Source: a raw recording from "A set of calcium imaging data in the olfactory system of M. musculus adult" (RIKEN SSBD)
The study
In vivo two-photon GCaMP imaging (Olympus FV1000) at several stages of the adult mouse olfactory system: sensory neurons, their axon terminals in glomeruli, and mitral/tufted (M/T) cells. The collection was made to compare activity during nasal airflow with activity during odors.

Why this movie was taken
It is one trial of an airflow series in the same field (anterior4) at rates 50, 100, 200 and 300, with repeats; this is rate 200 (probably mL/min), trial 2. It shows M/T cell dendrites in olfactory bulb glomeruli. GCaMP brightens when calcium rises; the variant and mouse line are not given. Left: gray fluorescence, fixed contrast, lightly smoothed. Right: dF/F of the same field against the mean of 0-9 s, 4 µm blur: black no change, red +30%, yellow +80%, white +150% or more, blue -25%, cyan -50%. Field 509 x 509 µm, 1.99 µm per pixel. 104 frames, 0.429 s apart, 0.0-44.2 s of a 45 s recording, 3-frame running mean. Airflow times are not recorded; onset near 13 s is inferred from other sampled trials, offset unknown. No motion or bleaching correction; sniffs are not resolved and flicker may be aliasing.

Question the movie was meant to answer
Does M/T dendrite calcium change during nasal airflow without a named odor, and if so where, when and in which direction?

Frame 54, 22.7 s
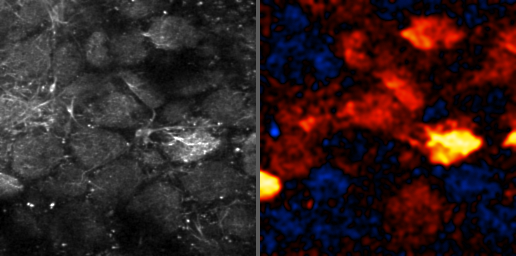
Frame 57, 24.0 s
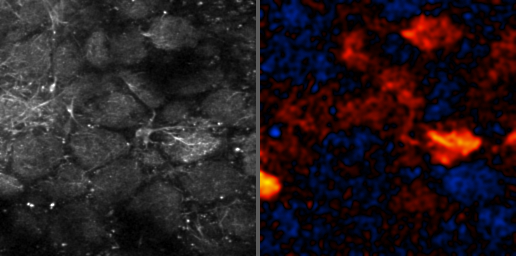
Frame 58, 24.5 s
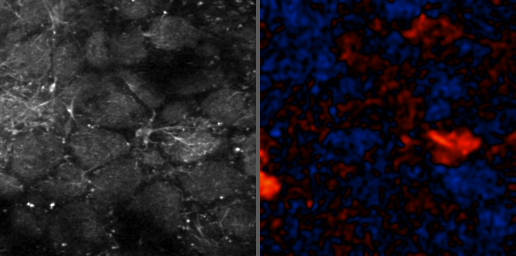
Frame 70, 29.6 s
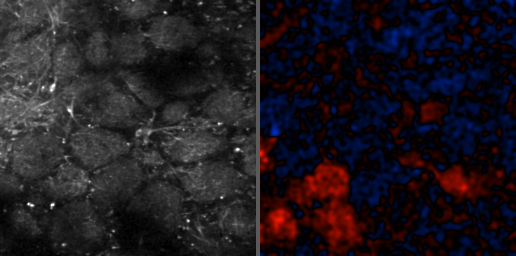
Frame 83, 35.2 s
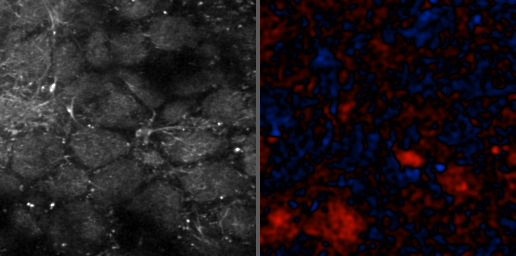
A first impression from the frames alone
Offset rise outlasts the excitation whose collapse it follows. Seen: both tufts leave their dips at 24-25 s as excitation collapses elsewhere, then hold about +15-20% until 37-39 s. According to the notes, one of them rises at this time in every sampled trial. Known: GCaMP decay cannot hold a signal this long. Inference: continuing input or network drive sustains it. It lasts longer than the roughly 10 s response, which a simple post-inhibitory burst would not easily do. It could encode the end of airflow, or be a return to a tonic level above the pre-flow one.

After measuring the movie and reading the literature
A glomerulus that brightens when airflow seems to stop
In one field of one mouse's smell centre, one small cluster of nerve-cell dendrites brightened above its starting level at the time nasal airflow seems to stop, in all six trials (three strong-flow, three weak-flow), and stayed raised for about 3 to 12 seconds.

The tests that would settle the interpretation are missing: airflow duration was not varied in these movies, there is no no-flow trial, and no flow or breathing trace. What follows is a firm observation with an inferred cause.

During airflow most responsive mitral/tufted tufts brighten; a few along the lower edge dim. In the main movie G1 and G2 sit 5-6% under baseline, cross half-rise at 24.9 s, reach 16-17%, and stay above half their overshoot until 36.9 s. They decline slowly rather than hold. The change fits the glomerular outline: G1 steps by 20.7%, its ring by 3.7%. Excited neighbours decay within one to two seconds, so the indicator cannot hold such a signal. The running mean, reference window and colour coding cannot produce it.

G1 repeats in six of six movies, with steps of 13.5-23.3% against pre-flow fluctuations of at most 4.9%. Ranking every grid point by its worst case over the five movies not used to choose it puts G1 first in the field. G2 does not pass: the full pattern is present in three of six and absent at rate 50. 

In three of three weak-flow movies the main excitation is gone by about 17 s, yet G1 steps at 24.5 s. The collapse of strong excitation in this field is therefore not needed. In strong flow the neighbours' fall at 24.0-24.5 s marks the probable end of airflow; in weak flow that marker is poor, present at best in 100_2. Also against a clean reading, a diffuse left-side step of 8-11% accompanies G1 in weak flow; it inflates the step, though G1 still exceeds it by 7-12% over the pre-flow level.

The long duration is the weaker part. G1 stays above half its overshoot for 9.0-11.6 s after strong flow but 2.6-6.4 s after weak flow; only one of six exceeds 10 s. Those weak-flow movies also differ in image plane or state, so the link to flow is only a lead. One movie stays raised to its end, two end below their start. Another dimmed tuft, Gx, overshoots too, late and small, in six of six. Rebound, disinhibition, resumed breathing and tonic activity all remain possible; mitral cells can burst for over 100 s.

OFF responses and variable rebound after odor inhibition are already reported in the mouse bulb (PMC3578271). What remains new is the setting: airflow without a named odor, M/T dendrites, a prompt step at four flow rates, and a seconds-long tail, in one glomerulus of one field. The probable source paper could not be opened, so it may already show this.

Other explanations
1. Switch to or drift of tonic activity explains the tail. For: width ranges 2.6-11.6 s; 100_2 remains +8 to +10% to the end while 100_1 and 50_1 end 3-4% below pre-flow; mitral bursts and bistability are known. Against: 3 of 3 high-flow widths agree (9.0-11.6 s). About 35% for the tail, under 10% for the step.
2. Resumed natural breathing or ambient odor drives the tuft. For: time course of seconds, breathing unrecorded. Against: nothing decisive. About 25%.
3. Ordinary rebound alone. For: dip precedes overshoot in G1; another suppressed tuft, Gx (x238,y222), also overshoots, late and smaller (means +2 to +7% at 33-40 s in 6 of 6), so overshoot after suppression is not special to G1. Against: the prompt G1 step differs from Gx, still -3 to -5% at 25-28 s; deepest dips do not give longest tails. About 25%, overlapping with 1.
4. Focus, motion, breathing-related or optical change. Against: ring step 2.3-8.2% versus G1 13.5-23.3%. For: diffuse left-band step of 8-11% in low-flow movies and drift of 0.3-0.5 px in 300_3 and 100_2. It inflates the low-flow step, but the left band itself overshoots pre-flow by only 0.1-2.3% there and G1 exceeds it by 7.4-12.1%. About 7%.
5. Fixed clock event unrelated to flow: not testable, about 5%.
6. Local haemodynamic brightening: not testable with one colour, about 5%.

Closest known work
Nearest: PMC3578271 (opened). Mouse bulb juxtaglomerular cells and glomeruli: OFF 3% of cells and 2% of glomeruli, INHIBITED 12% and 11%; 4 of 7 inhibited cells show rebound above prestimulus level, variable in size; OFF latency follows stimulus duration. Same: suppression, offset response, variable overshoot. Different: odor (typically 2 s), juxtaglomerular cells/glomeruli rather than M/T dendrites; no ~10 s tail in the passages read. Left as new: airflow without a named odor, M/T dendrites, prompt step at four flow rates, seconds-long tail, in one glomerulus.
PMC13116878 (opened): airflow shapes basal glomerular activity; cites airflow responses in about 50% of OSN and 80% of M/T glomeruli; no offset result in passages read.
PMC4254087 (opened): rat mitral bursts >100 s and bistability; spontaneous, a candidate for the tail.
PMC3027679 (opened): deodorized airflow and M/T activity in rat; no offset overshoot in passages read.
PMC6397952 (opened): ON/OFF-like M/T responses to odor concentration steps, sniff scale.
PMC11908152 (opened): suppressed M/T glomeruli with odor; offset not covered in passages read.
PMC5719977 (opened): searched for offset and rebound, no match.

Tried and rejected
Rejected: dependence of the rise on collapse of strong excitation within the field (3 of 3 low-flow movies); indicator decay; in-plane drift and bleaching in the main movie. Rejected: E3 as an offset marker in 100_1 and 50_1. Rejected: 'another suppressed tuft has no overshoot'; Gx has a late one in 6 of 6. Rejected: the two further tufts as reliable members. The automatic fall times in a check were faulty (threshold met during the rise) and were replaced by widths around the peak; a check half-falls use zero rather than the pre-flow level. Tail length versus dip depth: no consistent relation.
Processing: the 3-frame running mean blurs timing by about 0.4 s and makes neighbouring frames dependent, but cannot make an 11 s event; the 0-9 s reference sets zero, so 9-12.5 s was used as a second reference and overshoot stays in 6 of 6; colour coding is continuous. All frames and whole field were measured, not excerpts. Single optical plane: axial shift cannot be fully excluded.

